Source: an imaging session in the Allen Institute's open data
# Twenty-five listeners: where local excitation goes in a patch of motor cortex

When light made a few neighbouring excitatory neurons fire in the upper motor cortex of this mouse, almost none of the surrounding cells followed. Most became slightly quieter. But 25 of the 429 active cells answered strongly, and to about half of all the sites stimulated near them. I call them listeners. They behave like inhibitory interneurons that pool local excitation, although no marker confirms this.

The same 25 cells stood out again when the mouse worked for water. They surged together around nearly every reward, beginning before the tongue touched the spout, while a second group of cells fell silent. The one neuron that actually controlled the reward burst mainly with this seesaw while rewards were cheap, and increasingly between its swings as the task got harder.

## The circuit and the experiment

Layer 2/3 of motor cortex contains excitatory pyramidal cells, which connect sparsely to one another, and a minority of inhibitory interneurons, which connect densely with them. Whether a local burst spreads or is put out depends on which of these partners it brings to threshold.

The mouse was a five-month-old female in her eighth session of a brain-computer interface task. Cells were imaged 58 times a second, 150 µm deep in primary motor cortex, over roughly 0.9 by 0.45 mm. (Distances are scaled to fit the size of cell bodies; the recorded calibration would double them.) Her genotype (Slc17a6-Cre with Ai230) is designed to put the light-gated channel ChRmine, along with the calcium indicator XCaMP-G, in glutamatergic neurons. A virus added the indicator GCaMP8s to neurons of any type. Inhibitory cells should therefore be visible but not directly excitable by light. Activity is given as ΔF/F, the fractional rise in a cell's fluorescence.

In the task, one "conditioned neuron" drove a water spout toward the mouth. After a tone, the mouse had ten seconds to bring the spout within reach. She succeeded on 86 of 90 trials in 16 minutes. The spout followed the neuron with a lag of 0.3 s.

Four minutes of rest came before and after the task. The session opened and closed with about 22 minutes of mapping, in which a laser stimulated 100 sites, one every 0.6 s, for 62 ms. Each site was aimed at one cell and visited about 21 times per map. The target responded reliably at 95 sites, typically by about 3 ΔF/F.

## Six percent of the cells show nearly all the excitation

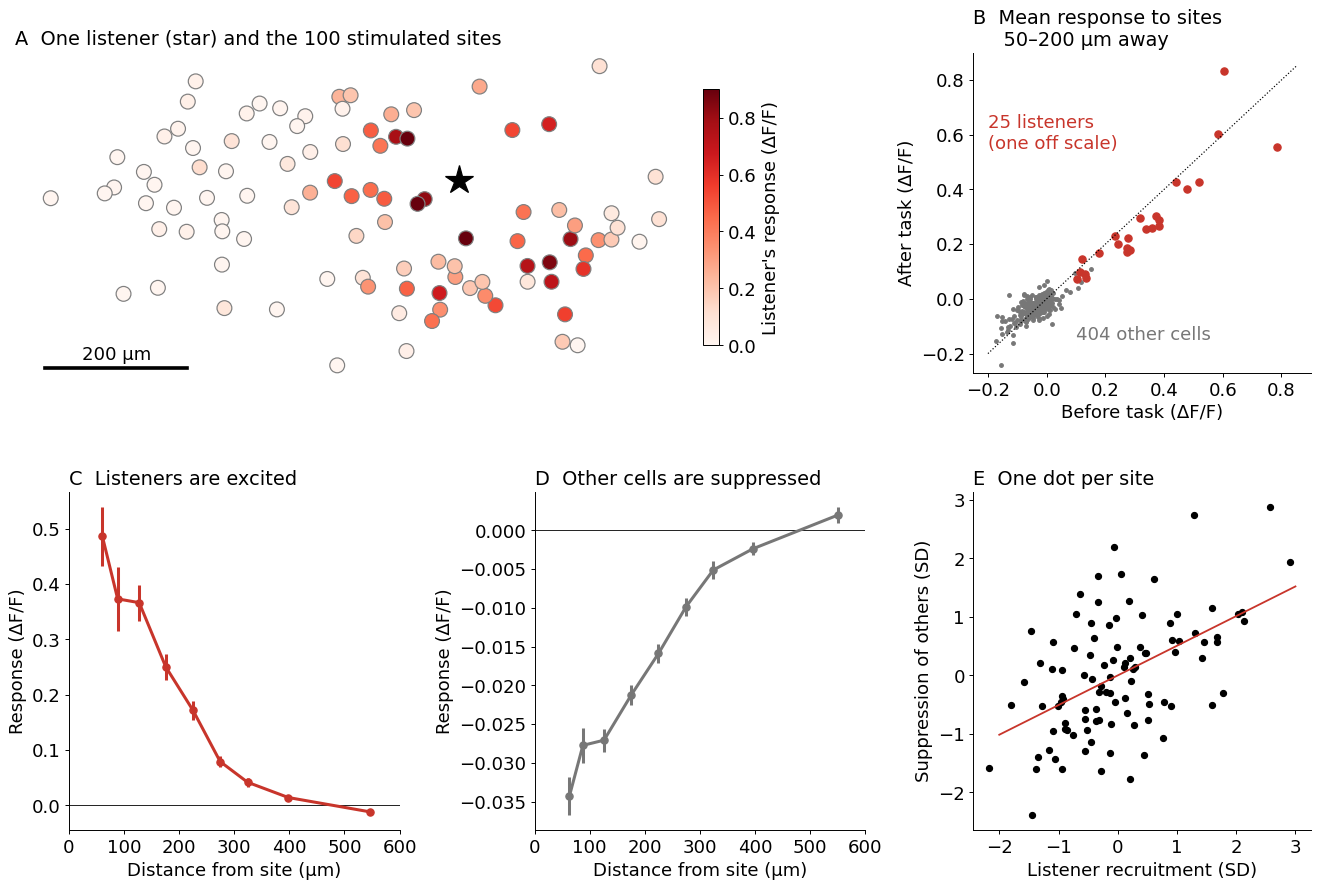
Beyond 50 µm from a site, where direct effects of the light had died away, 499 of 41,730 site-cell pairs showed excitation in both maps. Chance would give about one. The 25 listeners accounted for 473 of them, or 95%. Input too weak to make a cell fire would go unseen.

A listener responded to 52% of the sites 50–200 µm away. For all other cells the figure was 0.14%. The most receptive listeners answered 44 and 45 of the 100 sites (panel A shows one). A typical response was 0.4 ΔF/F. The chance of a response fell from 80% at 50–75 µm to 26% at 200–250 µm and 4% at 300–350 µm. Seen from the other end, 91 sites recruited at least one listener, and the median site recruited four or five.

Listeners were not a product of selection. Of 30 cells that qualified on the first map alone, 25 qualified again more than half an hour later, and no new cell did (panel B). The weakest of them grade into the rest of the population, so the exact count is soft. They were separate cells, at least 35 µm apart, and the tissue around them did not brighten when they responded.

The likely mechanism is dense convergence onto a particular cell type. In slices of young rat cortex, layer 5 pyramidal cells contacted Martinotti cells, a kind of somatostatin interneuron, in 43% of tested pairs, but contacted each other in only 14% (Berger et al., 2010, PMC2935452). Synapses onto Martinotti cells also strengthen from spike to spike within a burst. My best guess is that the listeners are somatostatin interneurons.

## The other cells are suppressed over the same distance

Of the other 404 cells, 86% became less active on average after stimulation 50–200 µm away. The drop was small, 0.025 ΔF/F, but it appeared in both maps and in raw fluorescence without any background correction. Its spatial profile mirrored that of the listeners' excitation (panels C and D). Both fell to about half by 200 µm and had nearly vanished by 400 µm.

Sites that recruited listeners more strongly also suppressed the other cells more, after allowing for distance (rank correlation 0.46, panel E). Recruitment measured in one map predicted suppression in the other, at about 0.3 in either direction, so shared trial-to-trial noise does not explain the link.

This is the pattern expected from a two-step circuit: excitatory cells fire listeners, and listeners inhibit the neighbourhood. Nobody stimulated or silenced the listeners here, however. Other interneurons whose spikes give little calcium signal could be recruited alongside them and supply the inhibition.

## Listeners respond after a delay

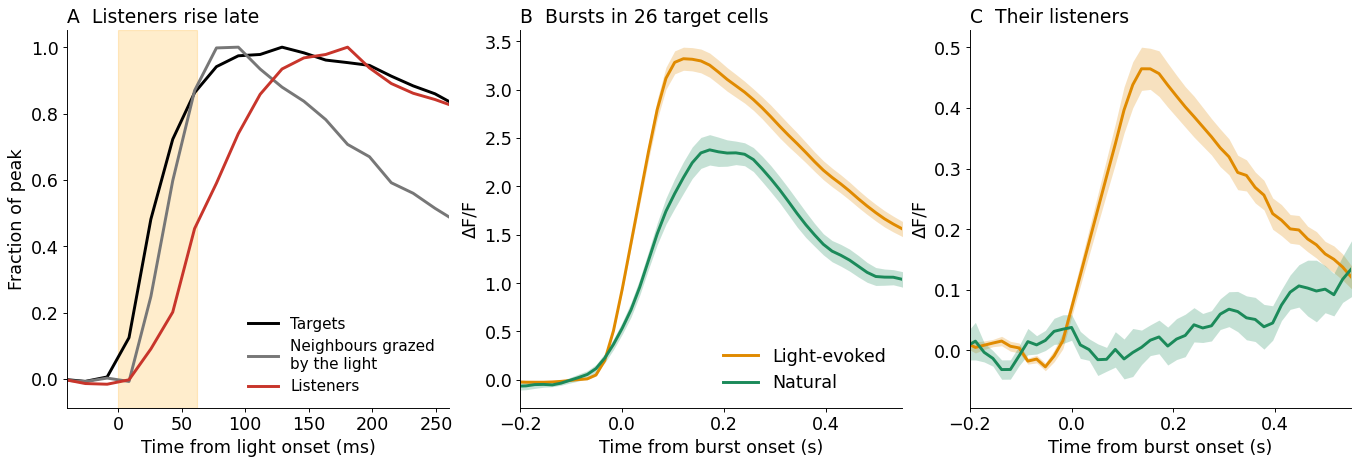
Targets reached half of their response 26 ms after light onset. Neighbours grazed by the edge of the light, whose responses were about as small as the listeners', took 35 ms. Listeners took 59 ms, so about half of their rise came after the light had gone off (panel A).

The delay argues against the simplest rival, that listeners are just unusually sensitive to stray light. So does their behaviour close to the beam. In the four cases where a site lay 10–20 µm from a listener, it rose by only 0.4 ΔF/F, against 0.9 for other cells. Late recruitment is what a synapse that strengthens during a burst would produce, although slower calcium handling in these cells, or their presumed lack of the second indicator, could add to it.

A few cells may not belong. Two listeners lay almost on an aim point and answered that site as fast as a target, probably because they share signal with a directly driven neighbour. Another, a dim cell near the edge of the field, gave enormous responses of about 2.5 ΔF/F and rose in 39 ms. It may carry the light-gated channel itself.

## One cell's natural burst is not enough

If a single neuron could fire its listeners, its own natural bursts should do so too. They did not. Outside the task, 26 targets produced 268 natural bursts that averaged about 70% of the size of their light-evoked ones (panel B). Their listeners rose by 0.37 ΔF/F after light, but by only 0.03 ± 0.02 after a natural burst (panel C, where bridging across the light pulse hides the delay). Distant listeners rose as much, and also drifted upward afterwards. The conditioned neuron was the clearest case. Its 98 largest natural bursts reached nearly 90% of the evoked size and still did nothing to the four listeners that its site reliably drove.

One possible reason is that a site is more than one neuron. Half of the cells 10–20 µm from the aim point also fired, and the average site drove about two identified cells. Six sites where the intended target responded weakly or not at all still excited distant cells. Yet sites that drove three or more visible cells recruited listeners no better than sites that drove one. If numbers matter, the deciding cells must be unseen ones, such as those above and below the imaged plane.

Listeners therefore seem to need a tight volley from several neighbours, or a faster spike train than these cells produce on their own. Natural bursts did rise more slowly, and the indicator may compress real differences in spike count. Work in mouse visual cortex is divided. Driving single pyramidal cells through a pipette recruited none of 32 labelled interneurons in one study (Frontiers in Neural Circuits, 2018, PMC5911487), but about 30% of nearby somatostatin cells in an earlier one that it discusses (Kwan and Dan, 2012). The maps here probably show the influence of small clusters and should not be read as single-cell wiring.

## In the task, listeners form one side of a seesaw

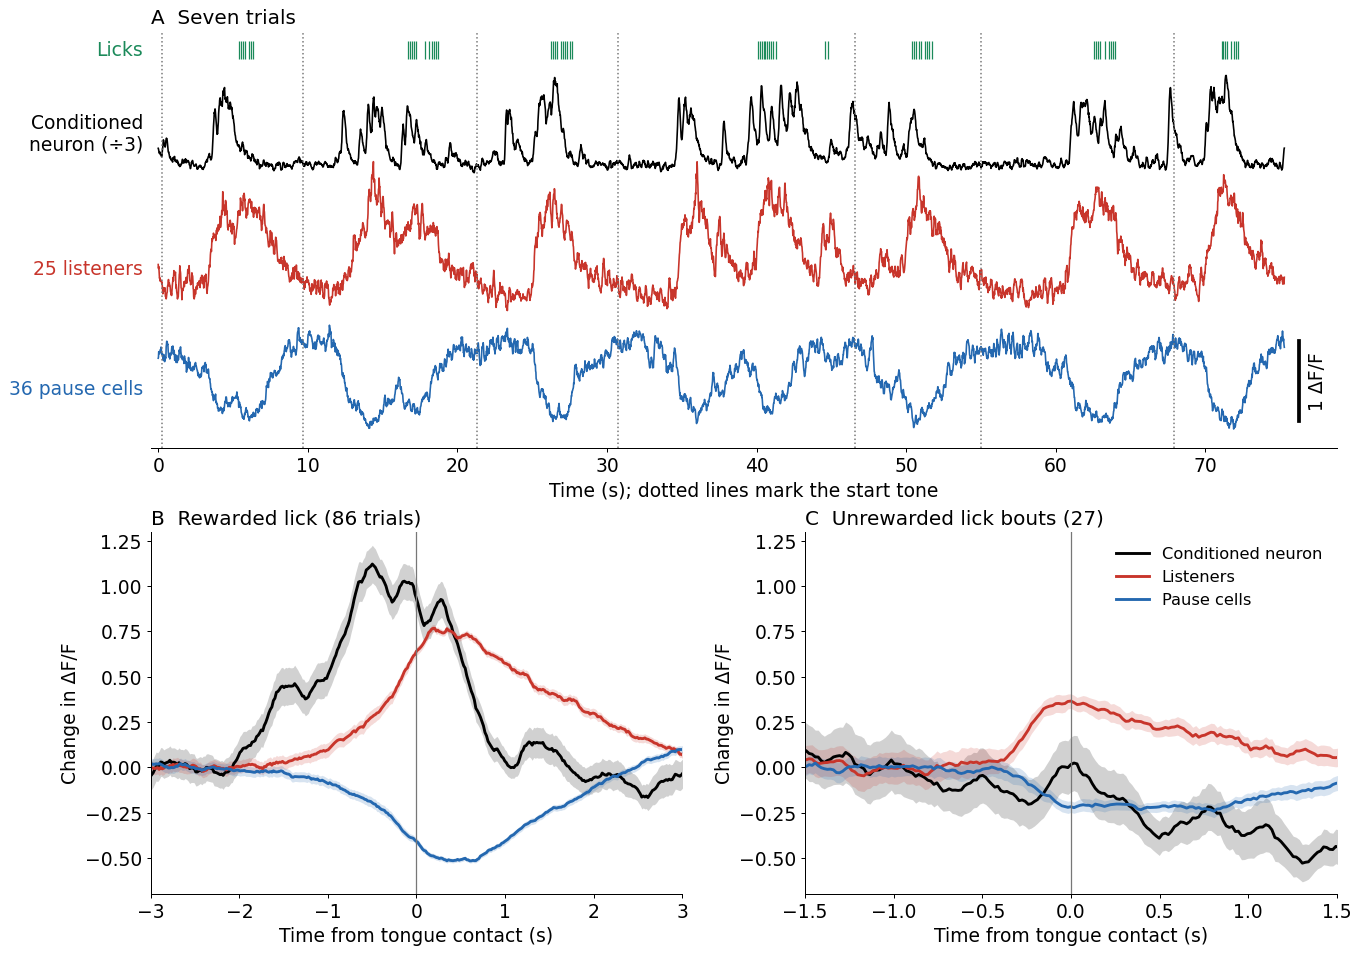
The listeners were identified by light alone, yet all 25 were among the 52 cells that contributed most to the rising side of the task's dominant activity pattern. Pairs of listeners had a mean correlation of 0.40, against 0.01 for other pairs. All 25 rose at reward, by 0.7 ΔF/F on average, compared with 58 of the other 404 cells. None clearly rose at the start of the trial.

Thirty-six other cells did the opposite. These "pause cells" were steadily active between surges and shut down during them (panel A). The two groups were anticorrelated at −0.80. The value was −0.79 when pause cells were chosen on half of the trials and tested on the rest. Estimated image motion and background fluorescence explained less than a tenth of the listeners' variance.

The seesaw tipped before the tongue arrived. On rewarded trials, listeners began to rise and pause cells to fall about 0.8–0.9 s before the rewarded lick (panel B). A fresh reward was not required. Before 27 bouts of unrewarded licking, most of them in the seconds after a drink, both groups switched about 0.3 s ahead of contact, and 51 cells in all became more active (panel C). The conditioned neuron showed no reliable rise before these bouts, so it is not simply a licking cell.

Of 129 surges in the task, 97 fell within a second of a lick. Most of the others came while the spout was still approaching, when a lick would have met only air. The surges probably accompany bouts of movement, but without a record of the body I cannot separate movement from arousal or expectation.

At rest the seesaw all but disappeared. Listeners surged eight times a minute in the task and twice in almost eight minutes of rest. What remained resembled the light-evoked map in scale: fast fluctuations were shared by listeners within 150 µm of each other (correlation 0.10) more than by those over 500 µm apart (0.03). In the task, even those distant pairs reached 0.27. Local pooling may thus operate at rest too, while the task adds a drive that spans the field.

It is tempting to conclude that listeners silence the pause cells. Pause cells were indeed suppressed about twice as much as other cells during mapping, although their higher ongoing activity explains up to half of the excess. But for about a minute in the rest after the task, pause cells held a high level of activity while listeners were mildly raised too. The two groups can be active together, so their opposition may come partly from separate inputs.

## The conditioned neuron met a rising price with time

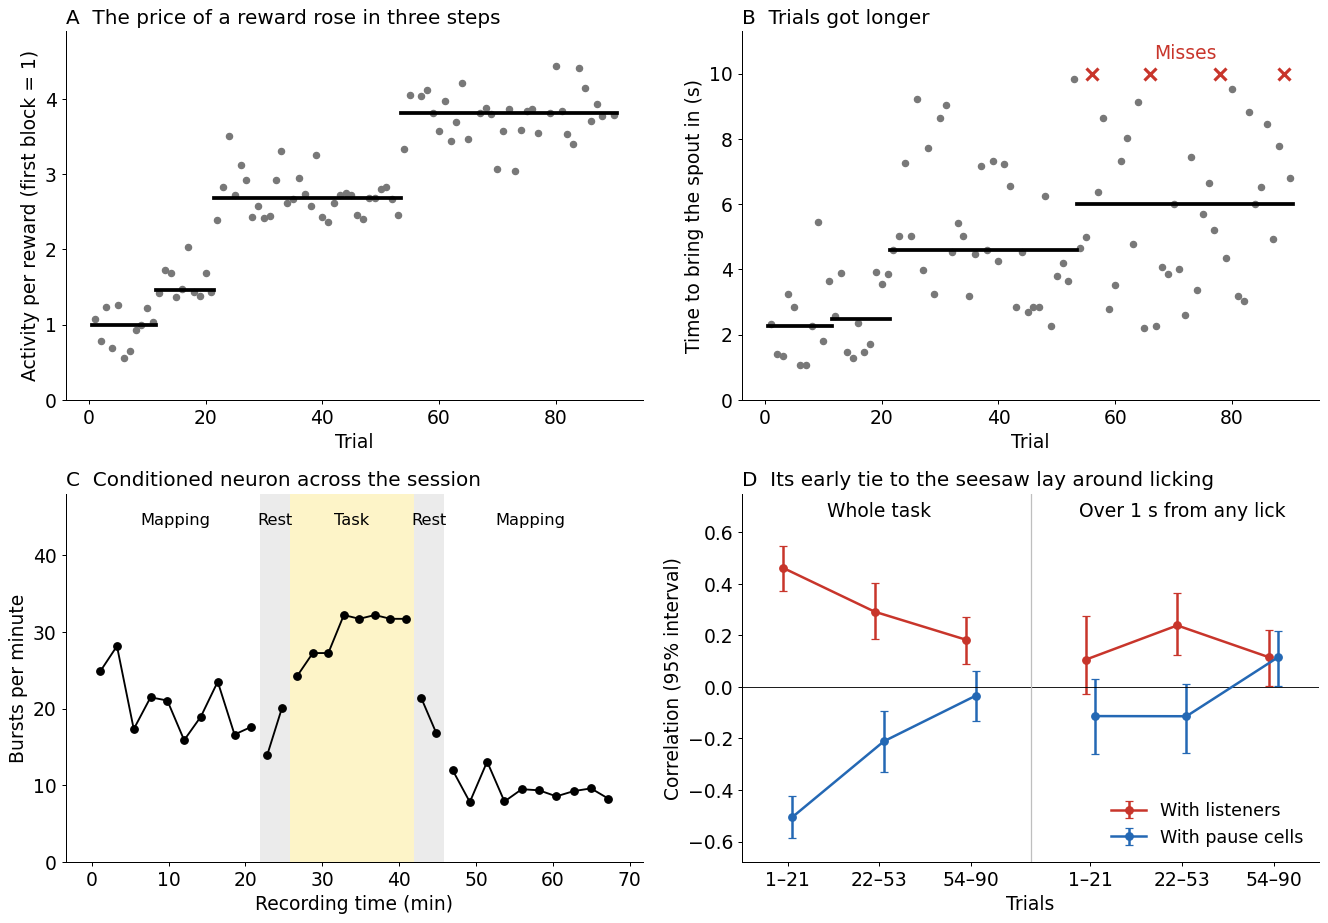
The activity needed to bring in the spout rose abruptly at about trials 12, 22 and 54, to 1.5, 2.7 and finally 3.8 times its starting value (panel A). I infer these steps from the spout's movements. Most likely the experimenter made the task harder. The median time to bring the spout in grew from 2.3 to 6.0 s, counting the four misses, which all came at the highest price (panel B).

The neuron's mean activity in the task was twice that of the preceding rest, while the typical cell's was unchanged. Its bursts became more frequent, from 23 a minute at the lowest price to 32 at the highest (panel C). They did not become larger, staying near 2.1 ΔF/F.

Most of the increase fell outside the part of the trial when the neuron could move the spout, where activity showed no trend. Activity in the second before the trial roughly tripled, from 0.2 to 0.7 ΔF/F. Replayed against the final price, the neuron's activity from the first 21 trials would already have succeeded up to 86% of the time, against the 89% actually achieved. That estimate is generous, because it counts bursts after the reward and in the following trial.

The neuron was active well before it earned anything. Its activity in the preceding rest would have met the final price less than a quarter of the time, but that was a quiet spell. Activity from the first map, or from the rest after the task, would have met it about half the time. During the first map it burst 21 times a minute without being stimulated, nearly as often as at the start of the task.

Across many sessions of a closely related task, conditioned neurons increased their activity about 2.2-fold within 40 trials (Daie et al., 2026 preprint, PMC12991118). This experienced mouse had an already active neuron, and she seems mainly to have kept it going for longer. Nor did the increase last. By the second map the neuron burst only 10 times a minute, perhaps reflecting falling thirst or alertness.

## Dearer rewards pulled the neuron's bursts away from the seesaw

In the first 21 trials the conditioned neuron burst as the listeners surged (correlation 0.46) and the pause cells fell (−0.51). In the last 37 trials these values were 0.18 and −0.03 (panel D). The seesaw itself stayed strong, going from −0.88 to −0.74. Cells that began with a similar tie to the listeners mostly kept it, although 15 cells in the field lost more than the conditioned neuron did.

The early tie lay almost entirely around licking. While rewards were cheap, a short run of bursts brought in the spout, and the neuron and the listeners rose together about a second before the first lick. Then 79% of its bursts fell within a second of a lick. At the highest price only 36% did, because the neuron had to work for seconds before the spout arrived. More than a second away from any lick, its correlation with the listeners was weak from the start and did not fall: 0.11 early and 0.12 late. Only a small shift against the pause cells remained, from −0.11 to 0.12.

The price alone could therefore explain most of the loosening, with no change in the circuit. The mouse may also have found a way to reach the neuron with less movement, or her effort may have drifted as she drank. Price and elapsed time rose together, so this session cannot separate these possibilities.

## The map kept its shape

Across 1,242 pairs of listeners and sites 50–300 µm apart, responses before and after the task correlated at 0.86. They were about a fifth smaller afterwards, while the targets' own responses shrank by about a tenth, so part of the loss probably reflects weaker stimulation or a weaker signal.

The conditioned neuron received no special treatment. Its site drove the same four listeners before and after, and the change in its influence was ordinary, in the middle third of all sites. No distant site reliably excited it. Daie and colleagues did find learning-related changes in local influence, by stimulating ten cells at once and comparing across days. Small changes between pyramidal cells would be invisible here, because such connections almost never produced a detectable response.

The picture from this one mouse is of a layer in which a brief, intense local volley chiefly recruits a few highly receptive cells and quiets the rest, while a lone neuron can burst without engaging them. If the listeners are inhibitory, that arrangement would suit this task: one cell could raise its firing without calling down the feedback that such a volley provokes. Labelling somatostatin cells, and silencing them during mapping, would test the idea directly.

